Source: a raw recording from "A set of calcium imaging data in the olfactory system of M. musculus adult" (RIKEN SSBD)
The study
In vivo two-photon GCaMP imaging of the adult mouse olfactory system, from sensory neurons to mitral/tufted (M/T) cells, made to compare activity during nasal airflow and during odors at several dilutions.

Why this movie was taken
It is one recording of many, from the odor series. The mouse is living and tracheotomized, with artificial sniffing (one cycle per 0.6 s, inferred). GCaMP3 reports calcium in M/T cells (dendrites in glomeruli, inferred). The odor is beta-citronellol 1:100 (dilution inferred from the file name). Stimulus times are not recorded; onset at about 55 s is inferred from signal timing in sampled trials of this series, and the end is unknown. Both panels show the same 509 x 509 µm field, 1.99 µm per pixel. Left: fluorescence in gray, fixed contrast. Right: dF/F against the mean of 48-53 s; black no change, red +30%, yellow +80%, white +150% or more, blue -25%, cyan -50%. There are 88 frames, 0.429 s apart, from 39.9 to 77.3 s of an 81 s recording, as a 3-frame running mean; dF/F is also blurred. There is no motion or bleaching correction. Single sniffs cannot be resolved; fast flicker or banding may be aliasing.

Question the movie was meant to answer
Does fluorescence in this field change around the inferred odor time, and if so where, in which direction and for how long?

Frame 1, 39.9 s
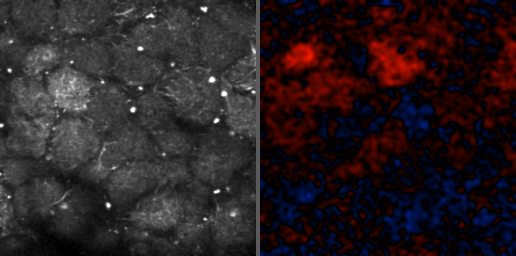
The mitral and tufted cells of the olfactory bulb are being watched where they collect their input, in the glomeruli. Each rounded territory here, very roughly 60-100 µm across, is probably one glomerulus packed with GCaMP3-filled apical dendritic tufts, and fine dendritic processes are visible in and between several of them. From other work, each glomerulus receives axons of sensory neurons expressing one receptor type. These axons release glutamate onto the tufts, while periglomerular and short-axon cells provide inhibition, so an odor can raise calcium in some glomeruli and lower it in others. Artificial sniffing keeps air moving through the nose, and airflow alone can drive sensory neurons. Beta-citronellol will test which glomeruli depart from that background.

About 15 s before the inferred odor onset, the tufts are already uneven in activity. Two separate glomeruli sit roughly 20-30% above their own later reference level, one of them dim at rest, so resting brightness does not predict activity. Several others are slightly below theirs. Since the reference comes later, these glomeruli may be more active now or their signal may fall before odor. Airflow-driven or spontaneous input is a likely cause, though slow drift, bleaching or sniff aliasing could contribute.

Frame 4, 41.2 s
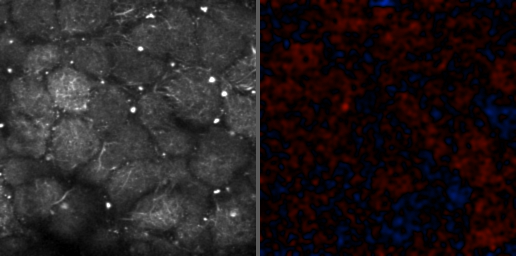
The two glomeruli that were most active lose their extra calcium together, falling from roughly 20-30% above reference to nearly level with it in about 1.3 s. The tufts were therefore probably in the tail of a brief burst of input. Once sensory drive drops or periglomerular inhibition builds, calcium is pumped out and GCaMP3 releases it over several hundred milliseconds, which fits this smooth decay, although frame averaging stretches it. Slow drift or bleaching, offered earlier, now looks unlikely for these two glomeruli: the fall is too fast and too local.

Meanwhile, the tufts of glomeruli on the opposite side of the field rise weakly, by perhaps 10-15%, peak as the first pair fades, and then begin to sink too. Glomeruli thus fluctuate out of step before the inferred odor onset, perhaps because airflow-driven or spontaneous input reaches them at different times, though aliased sniffing could produce similar staggering. An odor response will have to outlast or exceed these fluctuations.

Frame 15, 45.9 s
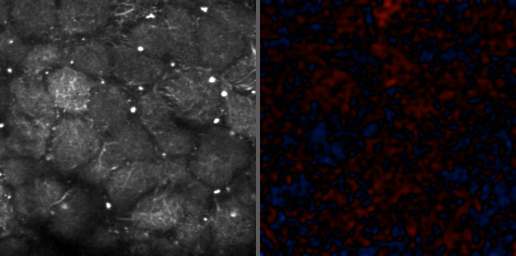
The tufts keep fluctuating glomerulus by glomerulus, with no common rise across the field. A glomerulus on one side peaks near 42 s, one at the lower edge near 42.5 s at roughly 15%, another near 43 s, and a third, rich in visible dendrites, goes from slightly below reference to roughly 10% above it near 44 s, then is nearly level again in little over a second. A smaller neighbour follows at 45 s. The brightest resting glomerulus and its neighbors at the side behave differently: they stay mildly raised, by roughly 4-8%, until about 45 s, then are nearly level, continuing a slow shared decline from about 10% at the start.

The brief raised patches largely fill individual glomeruli, which favors real activity over detector noise. In other work, sister M/T cells share one receptor's input and are coupled by gap junctions and glutamate spillover, so their tufts tend to rise together. Staggered airflow-driven or spontaneous input is probably the source of the bursts. The shared decline could be slowly falling tonic input or local bleaching, and any later dip in that group must be read against it. The frame averaging spans about as long as the bursts, so they may be shorter, and sniff aliasing remains possible.

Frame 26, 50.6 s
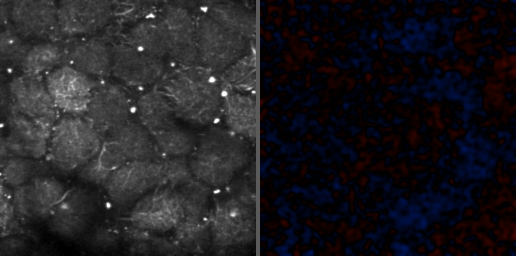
The tufts still swing glomerulus by glomerulus, and no odor-like response has begun. Near 46.8 s a glomerulus near the lower right corner and a dendrite-rich neighbour rise together by roughly 10%. They then part: the corner-side one is slightly below reference by about 48.5 s and level again by 50.6 s, while the neighbour stays up until about 48.9 s and only later dips. A third glomerulus, rimmed by coarse dendrites, is raised at 47.6 s and below reference at 49.8 s.

Each glomerulus thus seems to have its own waxing and waning input, perhaps airflow-driven or spontaneous. Periglomerular inhibition could shape the falls, but these dips do not demonstrate it: the reference now averages this very period, so troughs between bursts must fall below it. If sniffs are exactly 0.6 s apart, aliasing would produce beats of about 1.5 s, faster than these swings, though a slightly different sniff rate could fit.

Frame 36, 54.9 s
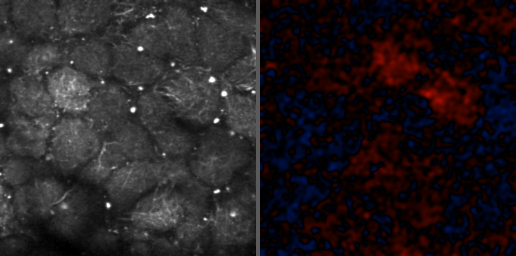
The tufts of the glomerulus rimmed by coarse dendrites enter a longer calcium rise. After the usual weak swings, they go from near reference at 52.8 s to roughly 10% above it by 53.7 s and reach about 15% by 54.5-54.9 s. An adjacent dim glomerulus, only patchily raised at first, joins at 10-15% by 54.9 s, while dimmer territories farther away lift faintly. The dendrite-rich glomerulus dips at 53.7 s but is back near reference within half a second.

Sensory axons feeding the first pair are probably releasing more glutamate. The rise begins nearly 2 s before the inferred odor onset, more than frame averaging explains, and is smaller than the earliest bursts, so another airflow-driven or spontaneous event is likelier than odor; persistence will help decide.

Since the start, several glomeruli, including the dendrite-rich one, one at the right edge and the brightest at rest, have also carried a ripple of about 2% with a period near 1.5 s, exactly what 0.6 s sniffs would look like at this frame rate. Airflow itself therefore probably drives these tufts before odor. The coarse-rimmed glomerulus barely shows the ripple, so its slow swings look like something other than aliased sniffing.

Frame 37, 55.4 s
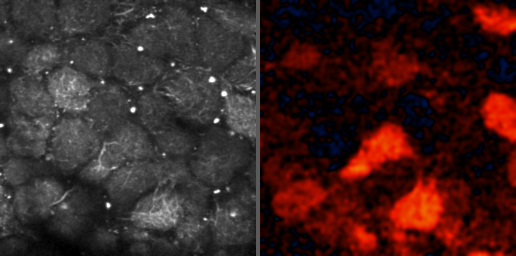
The odor response has probably begun: the tufts of at least four separate glomeruli gain calcium together within one frame interval, something the staggered swings before never did. The dendrite-rich glomerulus, one crossed by a thick branched dendrite and two at the field's edge go from near or slightly below reference to roughly 30-50% above it. Several others rise more weakly, and many barely change, as expected if beta-citronellol activates only some receptor types. Sensory axons are probably releasing glutamate in these glomeruli, opening receptors and voltage-gated calcium channels in the tufts. The signal fills whole glomeruli and extends along dendrites leaving the dendrite-rich one, placing it in M/T processes. Frame averaging probably understates the size and speed of the rise.

The glomerulus rimmed by coarse dendrites meanwhile sinks back toward reference, so its earlier rise was more likely background activity than the odor's start. Its dim partner instead holds at roughly 15%, so odor drive may already be joining its background activity. Inhibition from newly active glomeruli could hasten the first one's fall, but ordinary decay suffices.

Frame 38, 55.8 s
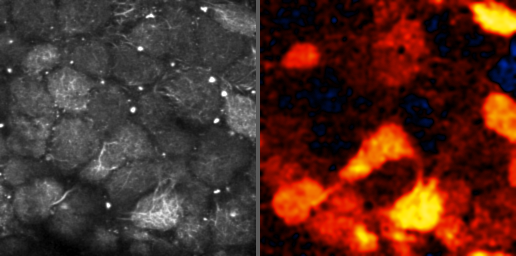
The odor response is still building, and more glomeruli are joining it. Tufts of the dendrite-rich glomerulus and the corner one climb from roughly 30-45% to about 90-100% above reference, well beyond any earlier burst, which strengthens the odor reading. The glomerulus with the thick branched dendrite rises less, to about 50-60%. Two others, only faintly raised before, reach roughly 35-50%. Receptors with different sensitivity to beta-citronellol would probably recruit their glomeruli at different speeds and strengths, though frame averaging blurs the true order.

Calcium also rises along the thick dendrite leaving the lower-left glomerulus and is strongest around the branched dendrite. M/T spikes, which in other work propagate into apical dendrites, could open calcium channels there, but a thick process also simply holds less unresponsive background.

Between two responding edge glomeruli, a territory begins to dip, to roughly 5-10% below reference. Periglomerular or short-axon inhibition, or lost background input, may be responsible; persistence will help.

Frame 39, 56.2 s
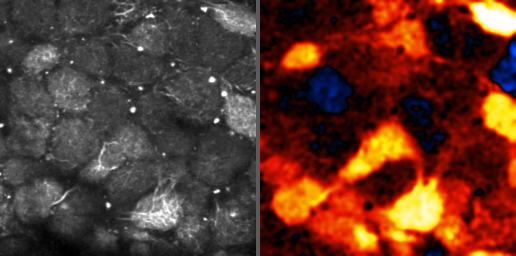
Odor drive is still rising, and suppression is now clear alongside it. Tufts of the corner glomerulus reach about 150% above reference, the top of the scale, and those of the dendrite-rich one about 110-130%. The small bright glomerulus roughly doubles its response, from about 35-40% to 70-80%, and an upper one reaches about 50%, so these later recruits are catching up.

The glomerulus that is brightest at rest steps from about level to roughly 7-10% below reference across nearly its whole area, and the suppressed edge glomerulus doubles its dip to roughly 10-20%. Dips that fill and stop at glomerular borders make movement unlikely. Periglomerular and short-axon cells, driven by the active glomeruli, could be inhibiting these tufts or reducing glutamate release from their sensory axons, letting resting calcium fall. Odor could also silence sensory input directly: in other work, M/T calcium dips were nearly always matched by a fall in glutamate, with little sign of lateral or feedforward inhibition (PMC8059884). The half-second lag behind excitation fits either, since slow GCaMP3 decay delays a dip caused by lost airflow-driven input.

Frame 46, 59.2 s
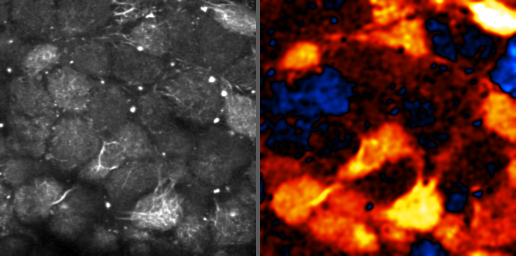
The odor response passes its peak, and suppression widens. Tufts of the dendrite-rich glomerulus crest near 57 s at roughly 130% above reference, then ease to about 100-110%, while the bright edge glomerulus slips from about 100% to 60%. The corner one stays at the top of the scale, and the upper glomerulus climbs on to about 70% before easing slightly. Such slow, uneven change suggests adapting sensory neurons or growing presynaptic inhibition with odor still present; an abrupt end to input should let GCaMP3 fall faster.

Some glomeruli respond only briefly. The one beside the dendrite-rich glomerulus goes from about 30% above reference to roughly 5% below, although its neighbor stays strongly active, so stray light cannot explain its swing. A larger one nearby returns to about reference. Suppression deepens at the edge, to roughly 20-30%. The territory beside the brightest resting glomerulus also sinks, to 6-7% below; its slow decline was under way before odor but now runs faster. Dips emerging 2-3 s after onset outlast GCaMP3 lag, so slowly building interneuron inhibition or fading sensory drive could contribute.

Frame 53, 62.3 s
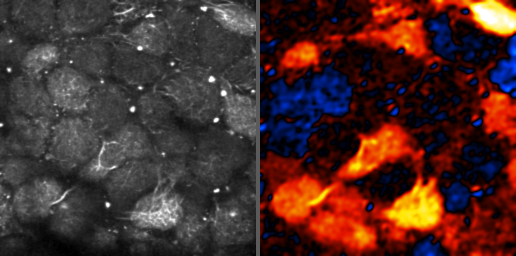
Odor drive to the tufts is probably still present but weakening, while some suppression keeps widening. Excitation sags at different rates over 3 s: the dendrite-rich glomerulus eases from about 100-110% to 80-90% above reference and the bright edge glomerulus from about 60% to 40%, while the corner one stays at the top of the scale. About 7 s after onset, GCaMP3 decay alone could not sustain these signals, so the sensory axons are probably still releasing glutamate. Receptor adaptation or presynaptic inhibition could explain the sag.

The suppressed glomerulus beside the dendrite-rich one darkens across nearly its whole area, to roughly 10% below reference. A larger neighbor slips patchily and faintly below from about 60.5 s. The territory next to the brightest resting glomerulus reaches about 10% below, but it was already fading slowly before odor, so only part of that dip can be a response. Building interneuron inhibition or falling sensory drive fits. Paired bright-dark edges at small puncta reveal that the tissue has moved by about 1.5 µm. Dips filling whole glomeruli are far larger structures and remain when this is allowed for, although the faintest patches stay uncertain.

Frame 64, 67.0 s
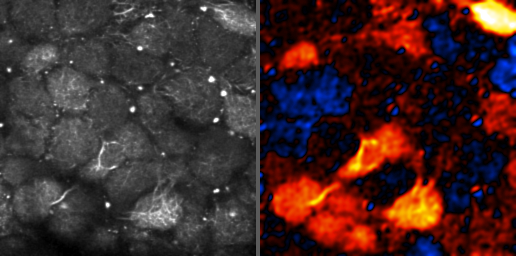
Odor drive still reaches the tufts about 12 s after the inferred onset, but it is slowly running down, and suppression has stopped spreading. The dendrite-rich glomerulus eases from about 80-90% to 65-70% above reference, and the upper glomerulus falls from about 50% to 30%. The lower-left glomerulus and the one with the thick branched dendrite weaken less, and the corner one stays close to the top of the scale.

The excited tufts also ripple by about 3-5%, with a period near 1.5 s; a small rebound near 64.8 s is one of these peaks. Sniffs 0.6 s apart would appear at just this period when sampled by so slow a scan, and frame averaging shrinks them several-fold. Each artificial sniff is thus probably still delivering odor and renewing glutamate release. No glomerulus drops abruptly, so odor withdrawal is not evident. Unequal sag favors adaptation or presynaptic inhibition differing between receptor channels over uniform bleaching.

The suppressed glomerulus beside the dendrite-rich one holds roughly 8-10% below reference, and the left-hand group largely persists. Weak rises elsewhere come and go within 1-2 s, so background fluctuations probably continue during odor.

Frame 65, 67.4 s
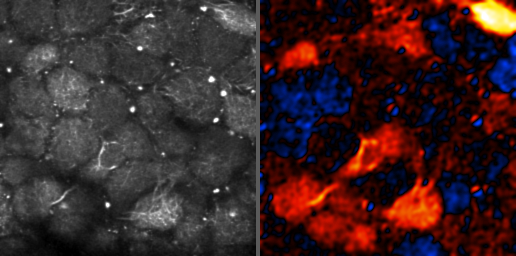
Odor drive to the tufts may be starting to end: several excited glomeruli lose calcium together within one frame interval, unlike the slow, unequal sag before. The dendrite-rich glomerulus falls from about 65-70% to 45-50% above reference, and the one with the thick branched dendrite and the lower-left one each lose roughly 15 points. The thick dendrites drop alongside their tufts, from about 70% to 45-55%. A shared fall across separate receptor channels suggests that their sensory axons are releasing less glutamate at once, as if odor were leaving the nose. The corner glomerulus slips only slightly from near the top of the scale, so a drop there could be partly hidden.

The left-hand suppressed group is not recovering, and a small territory beside the dendrite-rich glomerulus dips more fully. The shared fall is two or more times larger than the troughs of the 1.5 s sniff ripple, so a passing trough is an unlikely explanation. The puncta's paired edges barely change, which argues against a sudden sideways movement, though not against a focus shift. Continued decline would support odor withdrawal.

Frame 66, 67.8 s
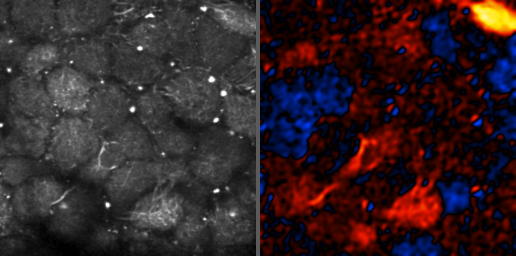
Odor drive to the tufts now appears to be ending: the fall that began in the last frame continues and reaches every clearly excited glomerulus. The dendrite-rich glomerulus drops from about 45-50% to 30% above reference, less than half its 67.0 s level in under a second. The lower-left glomerulus and the one with the thick branched dendrite sink to roughly 15%, and the excited edge glomerulus, already the most faded, reaches reference. The corner glomerulus finally falls visibly below the top of the scale, so its plateau has broken too. This speed approaches GCaMP3's own decay, as expected if sensory axons abruptly release less glutamate and the tufts clear their calcium. The thick dendrites fall too but still stand out, probably because they contain less unresponsive background.

The suppressed groups barely change, so their inhibition or reduced background drive outlasts the start of this fall. Their stability, with steady puncta edges, makes a focus shift less likely. Odor withdrawal about 12 s after the inferred onset is now the best reading, though the stimulus end is unrecorded.

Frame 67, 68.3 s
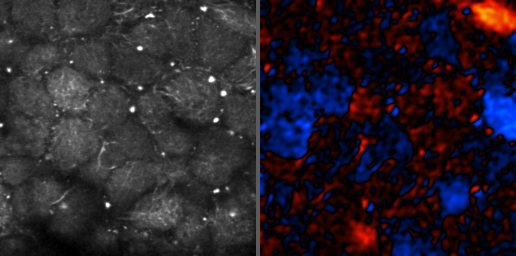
The odor-driven calcium is now nearly gone from most tufts, and some glomeruli overshoot into suppression. Within one frame interval, the dendrite-rich glomerulus falls from about 30% above reference to patchily just above it, and the corner one drops to roughly 50%. A small lower glomerulus stays near 25-30%, so clearance is not uniform. This strengthens the odor-withdrawal reading: sensory axons have probably cut glutamate release, leaving the tufts to clear calcium.

The glomerulus with the thick branched dendrite and the small upper-left one swing from weakly raised to about 5-10% below reference. The right-edge glomerulus, the same one that odor had driven to about 100%, plunges from about reference to 25-30% below, too fast and local for bleaching. Inhibition outlasting excitation could cause these undershoots, as could sensory axons too fatigued to answer plain airflow. The left-hand group and the territory beside the dendrite-rich glomerulus remain suppressed. In contrast, the edge territory that was suppressed throughout the odor climbs from 10-15% below nearly to reference, so its dip follows the stimulus and inhibition is not simply rising everywhere.

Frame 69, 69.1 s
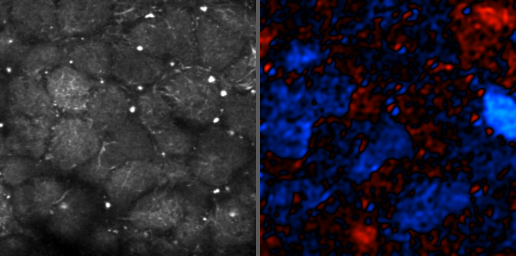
The tufts are completing their switch from odor excitation to undershoot. The dendrite-rich glomerulus, the strongest excited one after the corner glomerulus, passes through reference and by 69.1 s lies about 10-15% below it across nearly its whole area. Thin processes beside it also swing from above to below. The glomerulus with the branched dendrite deepens to about 10% below, the dendrite itself loses most of its excess calcium, the lower-left glomerulus dips, and the small upper-left one falls to nearly 20% below. GCaMP3 decay alone would stop at baseline, so these tufts probably receive less input than before odor, through lingering interneuron inhibition, fatigued sensory axons or reduced airflow drive.

The corner glomerulus keeps clearing, to about 25% above reference, while the small lower one stays near that level, suggesting slower decay or separate input. The right-edge glomerulus deepens to about 35% below and holds. The edge territory above it, suppressed during odor, does the reverse and climbs to roughly 5-10% above reference, a small rebound as if restraint had been lifted or its airflow drive restored. The territory beside the dendrite-rich glomerulus eases slightly and the left-hand group hardly changes, so suppression follows its own timing in each glomerulus rather than tracking one field-wide drift.

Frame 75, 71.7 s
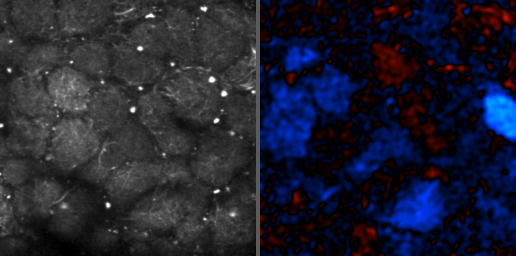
The tufts have moved from clearing odor-driven calcium into a lasting, glomerulus-specific undershoot. The dendrite-rich glomerulus deepens from about 10-15% to roughly 20% below reference, mostly by 70.4 s, then holds, while suppression beside it fades and leaves the dip largely confined to that glomerulus. A slow GCaMP3 tail would settle toward baseline, so its input is probably still reduced by lingering inhibition or by fatigued sensory axons answering airflow less. The right-edge glomerulus stays 35-40% below and the small upper-left one nearly 20%. The glomerulus brightest at rest eases briefly toward reference near 70.4 s, then darkens again, while its neighbors stay low.

Excess calcium keeps draining from the corner and small lower glomeruli, both now patchy at about 5-10%. The edge territory that rebounded eases back toward reference. From 71.3 s a dim upper glomerulus rises to roughly 10%, about the size of the pre-odor swings, so background input may be reappearing there. The tissue slips most of the way back to its pre-odor position by 71.7 s while the main dips persist, which makes displacement an unlikely cause.

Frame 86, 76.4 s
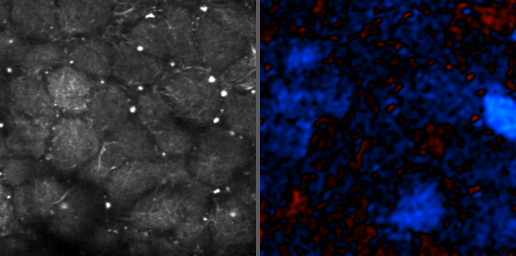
The tufts remain in a glomerulus-specific aftermath of odor, with some recovering while others stay suppressed. The dendrite-rich and small upper-left glomeruli hold nearly 20% below reference and the right-edge one about 30-35%, now some 8 s after the excitation collapsed. That is too long for GCaMP3 kinetics, so their input is probably still reduced. The faint 1.5 s ripple expected from aliased sniffs supports this: since about 69 s it has shrunk to roughly half or less of its pre-odor size in these three glomeruli, yet it persists at near its old size in the brightest resting glomerulus and in the lower-left one, which never sank far. Airflow therefore seems to drive the undershooting tufts less, whether through fatigued sensory axons, presynaptic inhibition or lingering inhibition of the tufts themselves.

The glomerulus with the branched dendrite returns from about 10% below to within 5% of reference by about 75 s, and the brightest resting glomerulus eases slightly by 76.4 s. The corner glomerulus keeps a patchy 10% excess. Background-like swings have returned: the dim upper glomerulus fades at 72.6 s, rises again from 73.4 to 75.6 s, then fades, while the coarse-rimmed glomerulus dips weakly. Bleaching could add to the faint field-wide dimming, only 2-3%.

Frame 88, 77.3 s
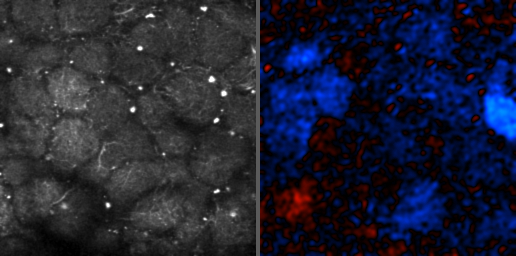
The tufts are still leaving the odor aftermath one glomerulus at a time, and background-like input is reappearing. The dendrite-rich glomerulus eases from nearly 20% to 10-15% below reference, the first clear lift in its undershoot, as expected if lingering inhibition or sensory fatigue is wearing off. The corner glomerulus loses most of its patchy excess. The lower-left glomerulus, which responded to odor and then dipped, climbs to roughly 10-20% above reference, strongest on one side, so its sensory axons can probably drive it again. That rise matches pre-odor swings in size.

Recovery is not shared: the right-edge glomerulus stays about 30-35% low, the small upper-left one deepens to about 20-25%, and the bright-at-rest member of the left-hand group deepens again to about 15%. These opposite changes argue against field-wide bleaching as the main cause, though it may dim the background by a few percent. Excitation thus lasted about 12 s, whereas suppression, still present some 9-10 s later, outlasts the movie.

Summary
Sensory axons carrying one receptor type converge on each glomerulus and excite mitral and tufted cell tufts, while local interneurons restrain them. Before odor (39.9-54.9 s), single glomeruli swung out of step by 10-25%, and several carried a faint ripple matching aliased 0.6 s sniffs, so airflow probably drove them. From 55.4 s several glomeruli gained calcium together. Within about 2 s the corner glomerulus reached at least 150% above reference and the dendrite-rich one about 130%. Others stayed near reference or fell, by 7-10% in the glomerulus brightest at rest and 20-30% in an edge territory, through interneuron inhibition or lost sensory drive. Excitation then sagged at unequal rates, consistent with receptor adaptation or presynaptic inhibition. From 67.4 s the excited glomeruli fell nearly together, as if odor had left the nose; most had lost their excess within about 2 s, the corner one more slowly. Several passed below reference, while the edge territory suppressed by odor recovered and briefly rebounded. At 77.3 s the dendrite-rich glomerulus was recovering and the lower-left one was active again, but the right-edge one remained about 30-35% low.

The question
Yes: fluorescence changes near the inferred odor time, in both directions, glomerulus by glomerulus. Near-simultaneous increases begin at 55.4 s, far exceed the swings at 39.9 and 54.9 s, persist at 62.3 s and collapse from 67.4 to about 69 s, so the longest last roughly 12 s. Decreases are clear by 56.2 s; one edge dip ends with the odor, whereas undershoots appear from 68.3 s and some outlast the movie. Two repeat recordings of the same odor show the same excited, suppressed and undershooting glomeruli. In one, excitation both starts and ends roughly 0.2-0.5 s late, as expected if it follows the stimulus. The movie answers where, which way and how long excitation lasts clearly, but the duration of suppression only partly. Attribution to beta-citronellol itself is still partial: there are no recorded stimulus times and no blank. The left-hand group's dip is also partly a slow decline that began before odor.

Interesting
1. Undershoot does not follow excitation strength. The right-edge glomerulus faded early and fell deepest (about 35% below), whereas the corner one, most excited, showed no clear undershoot; both repeats agree. In undershooting glomeruli the sniff-like ripple also shrank, suggesting that airflow drives them less, perhaps through sensory fatigue or presynaptic inhibition. Sure of the pattern, unsure of cause. Test: repeat trials while imaging sensory axon calcium, then block GABA-B receptors.

2. One glomerulus beside the dendrite-rich one switched from about 30% excitation to 5-10% suppression while its neighbor stayed active, and was similarly brief in both repeats. Slower lateral inhibition may overtake fast sensory input, but its glutamate input may itself fade: in other work, M/T calcium dips nearly always came with less glutamate (PMC8059884). Fairly sure of the switch, less of the mechanism. Test: glutamate imaging on the tufts, with blanks and silencing of short-axon cells.

3. Glomeruli fluctuated independently before odor, and these slow swings did not repeat consistently between recordings, so they are probably spontaneous or slowly varying input. The 1.5 s ripple is separate and fits sniffs seen through aliasing. The fluctuations are fairly certain, their source is a guess. Test: faster imaging with the sniff signal recorded, pausing airflow or changing its rate.

